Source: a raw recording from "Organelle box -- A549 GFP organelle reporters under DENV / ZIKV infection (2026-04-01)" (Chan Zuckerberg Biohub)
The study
Live human lung adenocarcinoma A549 cells, each well carrying one GFP-tagged organelle marker (SEC61B, TOMM20, EEA1 or CLTA), are imaged in 3D every 6 h on a spinning-disk confocal, in uninfected, Dengue-virus-infected and Zika-virus-infected wells. The collection allows organelles to be compared across these conditions.

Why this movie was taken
It is one of 17 Dengue fields with the TOMM20 marker (wells B3 and B4; this is B3); 16 Zika and 6 uninfected fields share the marker. It was not chosen for what it shows and may be uneventful. Left: GFP-TOMM20, marking the mitochondrial outer membrane, as a maximum projection that may not span the cells' full depth (gamma 0.7, fixed contrast; brightest parts can saturate). Right: label-free phase of the same field, one plane. Four frames, at 0, 6, 12 and 18 h after the first; filming began a few hours after virus was added, exact time and dose not given. 0.352 µm per pixel. No channel shows which cells are infected. Bleaching, drift and focus are uncorrected, and cells can move, divide or detach unseen between frames.

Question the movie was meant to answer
Do the amount, shape or distribution of the mitochondrial signal, or the number and appearance of the cells, change over 18 h in a Dengue-infected well, and if so, how?

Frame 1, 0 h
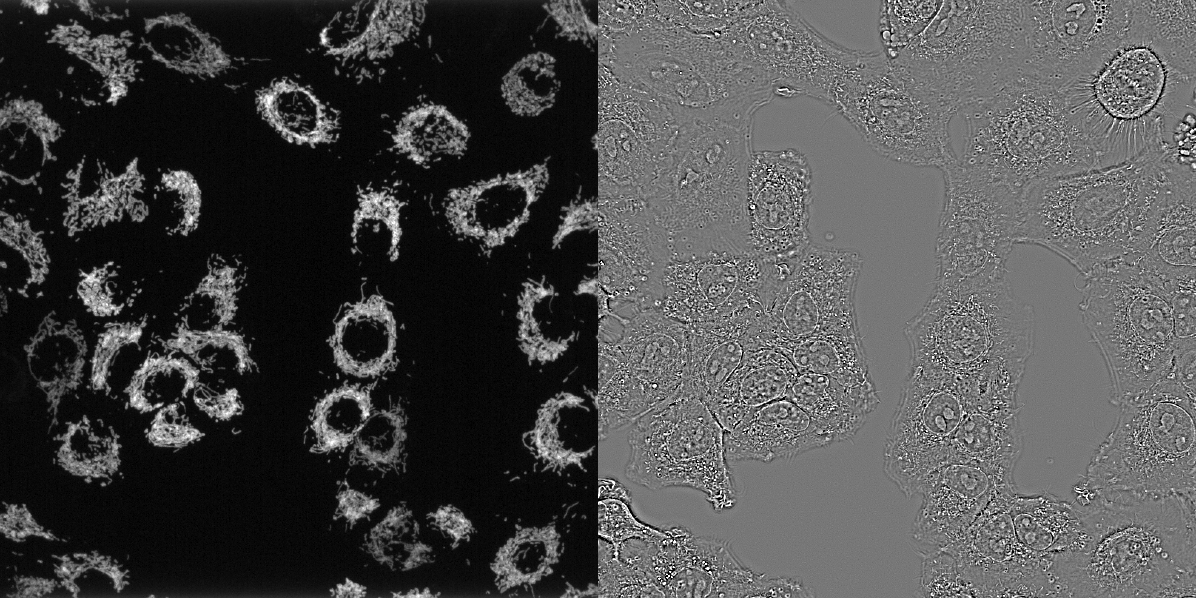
These A549 cells are flat epithelial cells growing in islands with cell-free gaps, and each holds a mitochondrial network that fusion and fission constantly remodel while microtubule motors position it. TOMM20, part of the import complex that admits nuclear-encoded proteins, outlines that network but does not report membrane potential or respiration. Dengue virus replicates on ER membranes, which contact mitochondria. In other work its NS4B protein favoured elongation by restraining DRP1, while its protease cleaved mitofusins, which would favour fragmentation, so the direction of any change here is open.

At this early stage the networks look largely intact. Mitochondria crowd around nuclei as rings or one-sided caps, with short rods and longer tubules reaching outward, while the thin lamellae facing the gaps hold few. That is ordinary for spread cells, whose mitochondria gather near the microtubule-organizing centre. TOMM20 brightness differs between neighbours, probably through unequal reporter expression. Most cells are well spread, with clear nuclei and nucleoli. One has rounded up on radiating retraction fibres, probably to enter mitosis, though early detachment is possible. Nothing here identifies infected cells, and since virus was already present for some hours, this is a reference point rather than a true uninfected baseline.

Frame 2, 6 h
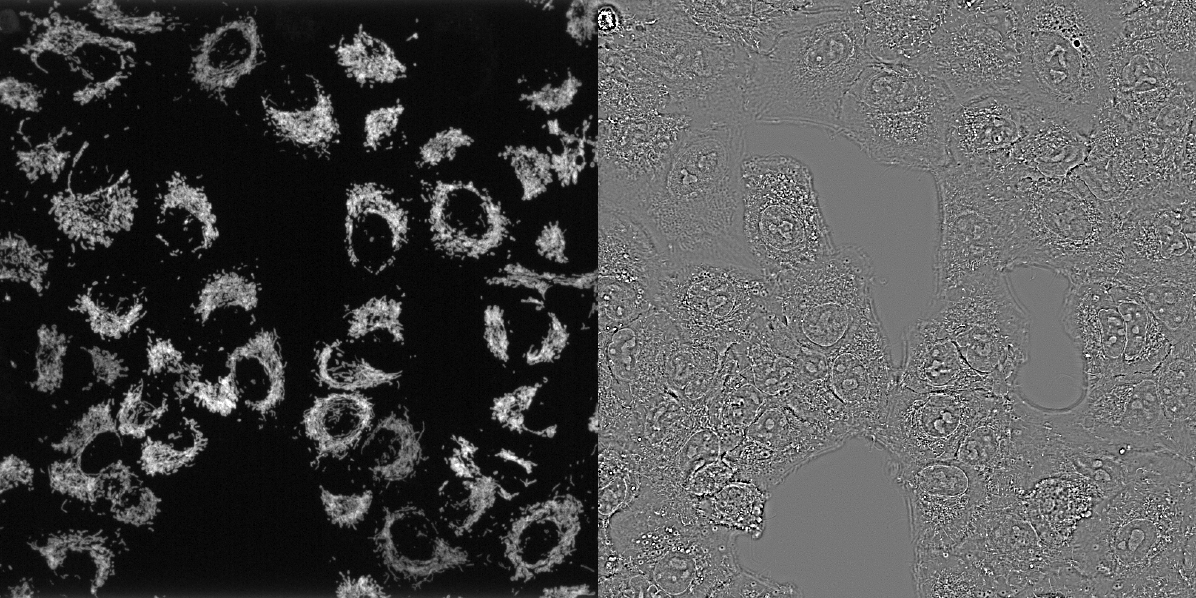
The monolayer is growing and closing its gaps, so these cells are still proliferating and migrating, with no sign of widespread virus-induced damage. Lamellae from opposing islands have met and split the large central gap in two, and the gap to its right has shrunk. Where single cells sat earlier, several close pairs of smaller cells now lie side by side, most likely daughters of divisions between frames. The rounded cell no longer stands out and spread cells occupy its place, which favours mitosis over detachment, though the division itself was missed.

Mitochondria have followed the cells. Many now form compact one-sided caps, and in one probable daughter pair they lie on the outer sides of the two nuclei, as if each daughter inherited a share. Short rods are common in some cells, while neighbours keep long parallel tubules, so there is no uniform shift toward fission or fusion. Recent division and crowding could explain this mix without infection. TOMM20 brightness per cell is broadly similar.

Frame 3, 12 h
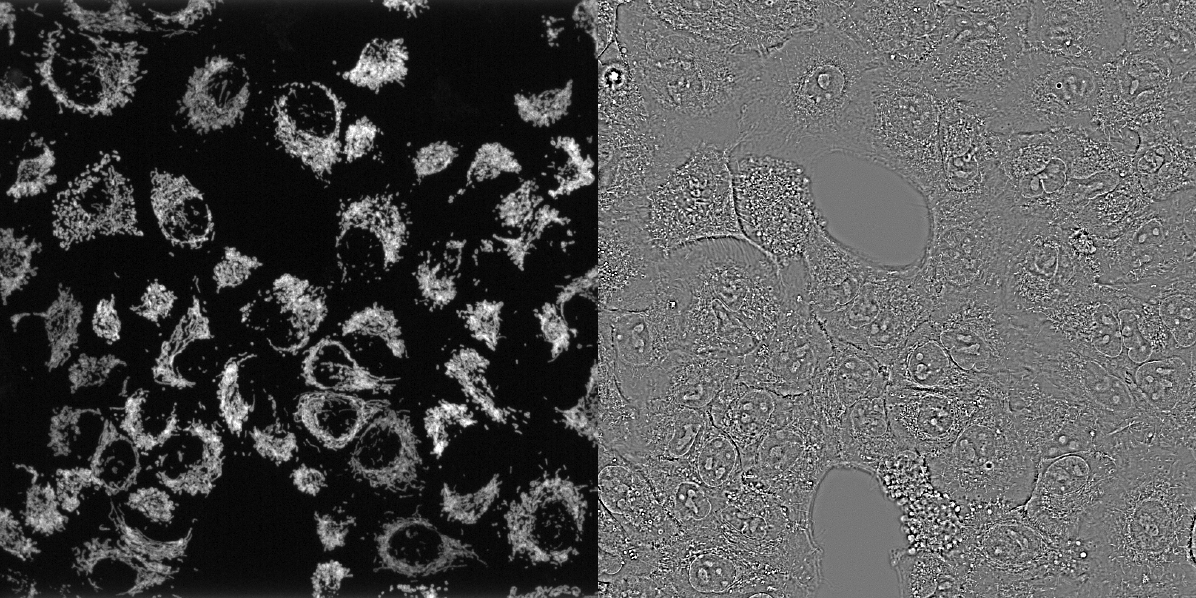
The epithelium keeps closing its gaps, while a few cells change shape strongly enough to suggest division or stress. The right-hand gap has sealed, the other two have each lost about half their area, and the many small mitochondrial caps suggest continued division and crowding. At the edge of the lower gap, where a cell with one nucleus and one mitochondrial cap lay at 6 h, there is now a two-lobed cluster of round, refractile blebs. Each lobe holds its own compact network at ordinary TOMM20 brightness, so these are probably two new daughters. Blebbing accompanies cytokinesis as well as apoptosis (PMC6933522), and this frame alone cannot exclude early death.

Beside the upper gap, two adjoining cells are densely granular with obscured nuclei and sharp borders, suggesting contraction and thickening. The right-hand one was granular from the start and keeps a compact network. The left-hand one was flat at 6 h; its mitochondria, already mostly short rods then, have lost their long outward strands and scattered as rods and dots. Approaching division is one possible cause, since mitochondria fragment in G2 in other work (PMC3542011); infection or other stress are alternatives, and no marker decides. TOMM20 shows no general loss and cells farther down retain long tubules, so the response is cell by cell.

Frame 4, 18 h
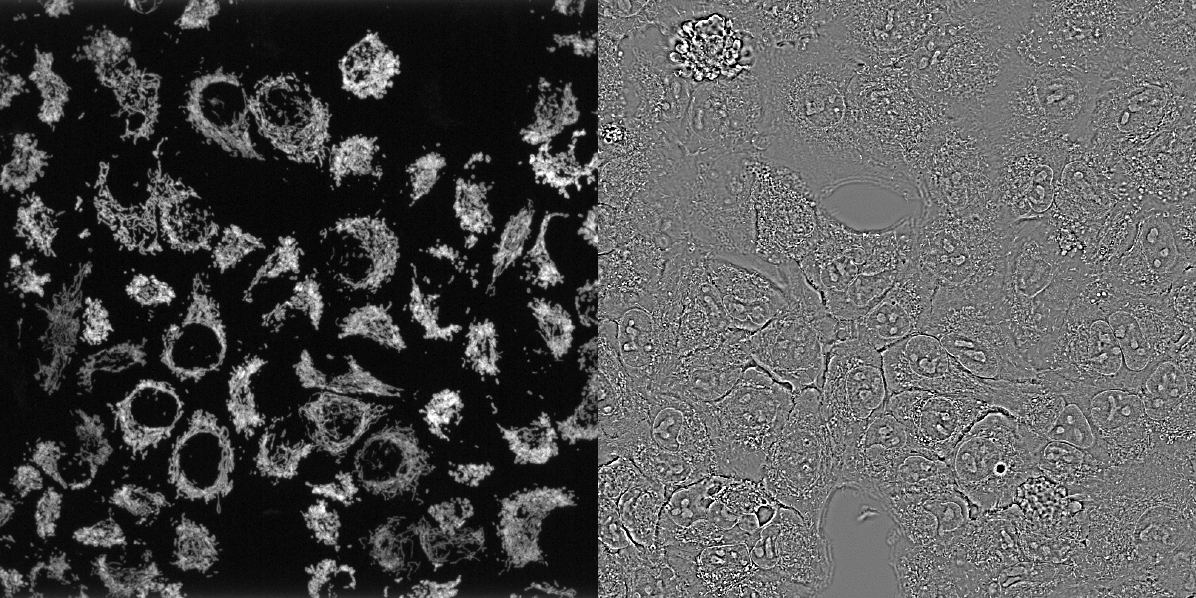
Two cells that looked abnormal at 12 h appear to have settled, so those changes were probably transient rather than steps toward death. Beside the upper gap, a flat cell occupies the place of the left-hand granular cell, a few micrometres nearer its neighbour, and its TOMM20 signal traces long, branched tubules with far fewer free ends. Assuming it is the same cell, it spread again while fusion rebuilt the network; a single network there gives no sign that it divided. Its right-hand neighbour remains granular. At the lower gap, two spread cells with clear nuclei and a compact network each now lie where the two-lobed blebbed cluster was, which favours a completed division over apoptosis.

New cells have changed in turn. One near the upper edge of the field is round and covered in large blebs over short, hazy, somewhat dim mitochondria; it may be dying, dividing or lifting off. A smaller granular cluster lies about 40 µm from the earlier blebbed one, over short, thick mitochondria, where a flat cell sat at 12 h. The upper gap has lost roughly 70% of its area and the lower about 40%, as cells pack more tightly. Networks still range from compact caps to tubular rings, without general TOMM20 loss. This field shows growth, crowding and scattered shape changes, but no shared mitochondrial response attributable to Dengue, though few cells may be infected or infection may still be early.

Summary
These A549 cells form an epithelium that spreads and divides into open space while each cell's mitochondria are positioned by motors and reshaped by fusion and fission. At 0 h, spread cells bordered large gaps, with mitochondria in perinuclear rings, caps and tubules. By 6 h opposing lamellae had met, and close pairs of smaller cells suggested recent divisions. The cell that was rounded at 0 h was probably mitotic. By 12 h the right-hand gap had sealed and crowded cells carried many compact caps. One flat cell beside the upper gap had turned granular, with scattered short mitochondria, next to a neighbour that was granular from the start. A cell at the lower gap had become a two-lobed blebbed cluster with a mitochondrial network in each lobe. At 18 h two spread cells lay in its place, so it had probably divided rather than died. A flat cell with long, branched tubules occupied the fragmented cell's place, which suggests recovery, although replacement between frames is possible. Another cell was now round and blebbed, its fate unknown, and the crowded epithelium persisted.

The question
The movie answers it partly. Mitochondrial networks multiply, and the area they cover rises from about 20% to 28% of the field, so total TOMM20 signal rises by roughly 40%, while brightness within networks stays nearly constant. Distribution shifts from mostly spread-out networks toward many small caps, as division and crowding would predict. Shape stays mixed: the fragmentation clearest at 12 h is local, and long tubules remain at 18 h. A few cells become granular or blebbed, but no death is certain. One uninfected field of the same experiment behaved alike: its covered area rose from about 19% to 31% with equally constant brightness, and it too held blebbed cells. That gives no evidence for a Dengue effect here, but one control field without an infection marker or exact infection time cannot exclude one.

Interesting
1. Blebbing here need not mean death. The blebbed cluster at 12 h held two compact networks at ordinary TOMM20 brightness, with one cell before it and two spread cells after it, and bleb-fringed cells with intact nuclei and mitochondria also occur in the uninfected field. Cytokinesis or respreading of daughters is the likeliest cause, with moderate confidence because the division itself was missed. The cell blebbed at 18 h, over dimmer mitochondria, remains open. Imaging every few minutes with DNA and caspase dyes would test it.

2. A bright and a dim cell below centre, probably the same pair, persist through all frames while cells nearby multiply. The bright cell's TOMM20 signal per unit network falls by about a third as its network spreads over a larger area, leaving the total roughly unchanged, while the dim cell stays steady. Spreading of a fixed amount of reporter would explain this, and so could a changing network depth. Eighteen hours without division is shorter than a typical A549 cycle of about a day, so arrest is not implied. A FUCCI reporter, then NS3 or envelope staining, would test cycle state and infection.

3. Both remaining gaps keep narrowing from 12 to 18 h, the upper by about 70% and the lower by about 40%. The lower gap runs out of the field, so its full area is unseen. Its slower closure may reflect that, differing edge motility, or rounding of the dividing cell on its border. This is tentative, from one field. Imaging every few minutes with an actin reporter, comparing infected and uninfected gaps, would test it.

